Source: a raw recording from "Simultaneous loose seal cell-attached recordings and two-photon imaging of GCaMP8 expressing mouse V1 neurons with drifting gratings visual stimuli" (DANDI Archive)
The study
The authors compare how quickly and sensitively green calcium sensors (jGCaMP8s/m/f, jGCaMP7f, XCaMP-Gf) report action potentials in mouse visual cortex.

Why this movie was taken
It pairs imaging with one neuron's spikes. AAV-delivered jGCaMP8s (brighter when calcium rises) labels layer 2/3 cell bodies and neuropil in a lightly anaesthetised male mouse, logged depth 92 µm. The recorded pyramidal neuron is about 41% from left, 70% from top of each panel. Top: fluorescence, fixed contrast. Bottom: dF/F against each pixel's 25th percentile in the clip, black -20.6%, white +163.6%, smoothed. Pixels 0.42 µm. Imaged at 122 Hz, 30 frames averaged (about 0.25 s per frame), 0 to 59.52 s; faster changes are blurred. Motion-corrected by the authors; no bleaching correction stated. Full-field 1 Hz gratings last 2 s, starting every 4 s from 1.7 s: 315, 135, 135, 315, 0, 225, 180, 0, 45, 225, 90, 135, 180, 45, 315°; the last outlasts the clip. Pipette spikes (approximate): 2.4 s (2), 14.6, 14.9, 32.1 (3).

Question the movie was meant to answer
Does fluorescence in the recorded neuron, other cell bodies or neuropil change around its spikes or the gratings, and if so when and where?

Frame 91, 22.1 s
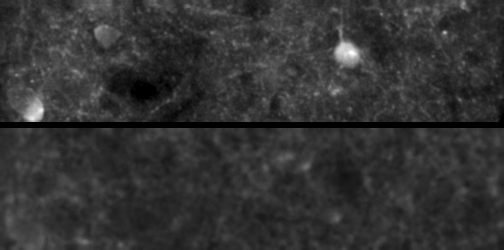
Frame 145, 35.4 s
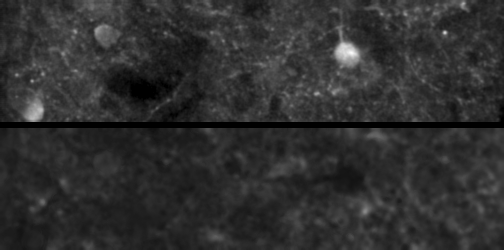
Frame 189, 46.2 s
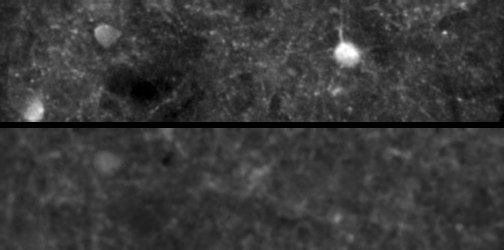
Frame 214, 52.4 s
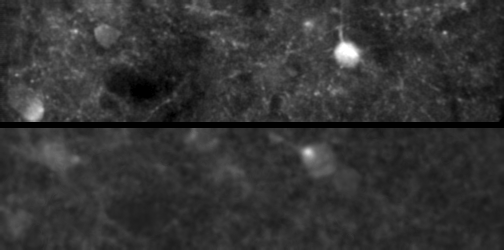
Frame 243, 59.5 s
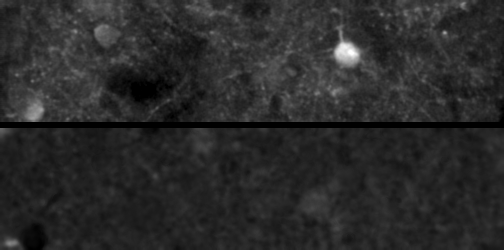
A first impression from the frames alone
Intense local calcium signal on or across the brightest soma's process, with only a modest somatic rise. Frames show a compact spot in line with the process, raised at 42.3 s and near the top of the dF/F scale at 44.0 s, also bright in raw fluorescence. The soma rises by only about 30% and is still modestly raised at 45.7 and 49.2 s. Established: dendrites can generate local calcium events. Inference: a local dendritic event may be only weakly expressed in this soma, or the soma may have high buffering or a sensor already bright at rest. A crossing neurite of another 90 degree-responsive cell is a strong alternative. The notes describe the soma's slow rise but not this compartment difference.

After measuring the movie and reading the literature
Bright spot is probably a crossing neurite
In one strong flash, a bright spot touching one neuron's process was not matched by a jump in the process below it or the cell body, so it more likely belongs to another cell's fibre lying across it, although a single imaging plane cannot prove that.

Whether the spot belongs to the bright cell cannot be settled here: there is one strong event, one plane, 0.25 s averaging and no z-stack. What follows is the more likely reading.

During the only 90° grating, a small spot beside the process of the brightest soma becomes very bright. It rises from 42.1 s, peaks at 43.5 s at 2.7-fold or more over baseline (clipped), and is nearly gone by 44.8 s. It is about sixteen standard deviations above its fluctuation elsewhere, without image shift. The event is real. The caption places the pipette-recorded neuron further left, so no spikes bear on this cell.

The first reader's main reading was a local dendritic event with a weakly responding soma. When the spot jumped by 538 units at 43.5 s, the process below it changed by -9 and -20 units, within noise, and the soma did not jump. Across all five spot peaks the process never rose beyond 1.2 SD, although the four small peaks are weak tests. The spot is centred off the process and elongated nearly across it. In a neighbouring cell the same correlation measurement does follow a process from its soma, at r=0.42-0.75 over more than 30 pixels. These results favour two structures over one.

The evidence for a crossing fibre is weaker. A tail continues obliquely on the far side of the process and follows the spot closely within the main event (r=0.86), and only 1-2% of random segments correlate as well. But it appears in 1 of 5 spot peaks, its axis was chosen after looking, and another direction reaches nearly the same correlation further out. The process itself rose slowly in the event by as much as the tail, or more nearer the soma, and correlates with the spot at 0.37-0.47 there; its far end shares some of the fast change. I therefore put a crossing or abutting neurite at about 78% and a branch of the bright cell at about 12%.

The parent is unidentified. The top-edge cell shares the spot's 28.0 s peak but not that at 59.0 s. The somatic rise is partly neuropil (+38% against +48%), with a slow component that is larger later, during another grating.

Averaging and projection matter. Optical overlap could itself create the apparent compartment difference, and 0.25 s averaging hides propagation. Display clipping flattens spot and soma peaks but did not create the spot.

Compact transients occur in 3 of 3 other movies, but this arrangement was not tested there. The source passages I read do not report it. The nearest opened paper, PMC6664352, already covers local dendritic events and neuropil contamination. Nothing new remains beyond one ambiguous example.

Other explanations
1. Local event in a side branch or distal part of the bright cell's process, poorly spread to the soma: about 12%. For: contact in projection; the far process end (y=1-4) shares part of the fast change (+31 units, SD 20, r 0.69), though scatter from the spot could do this; in-event process correlation 0.37-0.47. Against: no process or soma jump at 43.5 s, oblique axis, and signal on the far side of the process.
2. Back-propagation, or strong somatic buffering/saturated sensor: about 3%. Buffering in the soma cannot explain a process that does not jump with the spot.
3. Neurite of the top-edge cell (157-170,5), a specific form of the best explanation, no separate probability: whole-clip residual r 0.73-0.84; 0.40-0.56 outside the event. Shares the 28.0 s peak, not the 59.0 s one (+221 vs -77). Parent unidentified.
4. Other, including motion, focus or display artefact: about 7%. Shift ≤0.05 px, and the spot is present in fluorescence as well as dF/F.
Separate issue: the somatic rise is partly neuropil, with a slow component of its own.

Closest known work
PMC6664352 (review, passages opened) is nearest: dendritic calcium from back-propagation and from regenerative events, some spatially restricted or branch-specific; difficulty of attributing in vivo dendritic transients; neuropil contamination of somatic signals. There, the dendrites are related to known cells; here the parent is unknown. Nothing new is left beyond one unexplained example.
PMC10060165 (passages opened): same dataset; notes and corrects strong neuropil; does not describe this spot.
Not opened, search text only: PMC6974354 (coupled soma, trunk and tuft in layer 5 V1); PMC4697630 (local dendritic spikes, L2/3 V1); PMC10515957 (demixing of overlapping signals in Bessel imaging).

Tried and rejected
Clipped soma fluorescence was checked against the dF/F panel. Raw correlations were dominated by grating-locked neuropil, so local median neuropil was regressed out; this could leave or remove some shared signal. Assigning the spot to the top-edge cell failed on the 59.0 s peak. Confirming the tail in the four small peaks failed (0 of 4), though a proportional tail would be near noise. Onset lags at 0.25 s were uninformative. Only one 90° trial, so tuning and repeatability are untested.

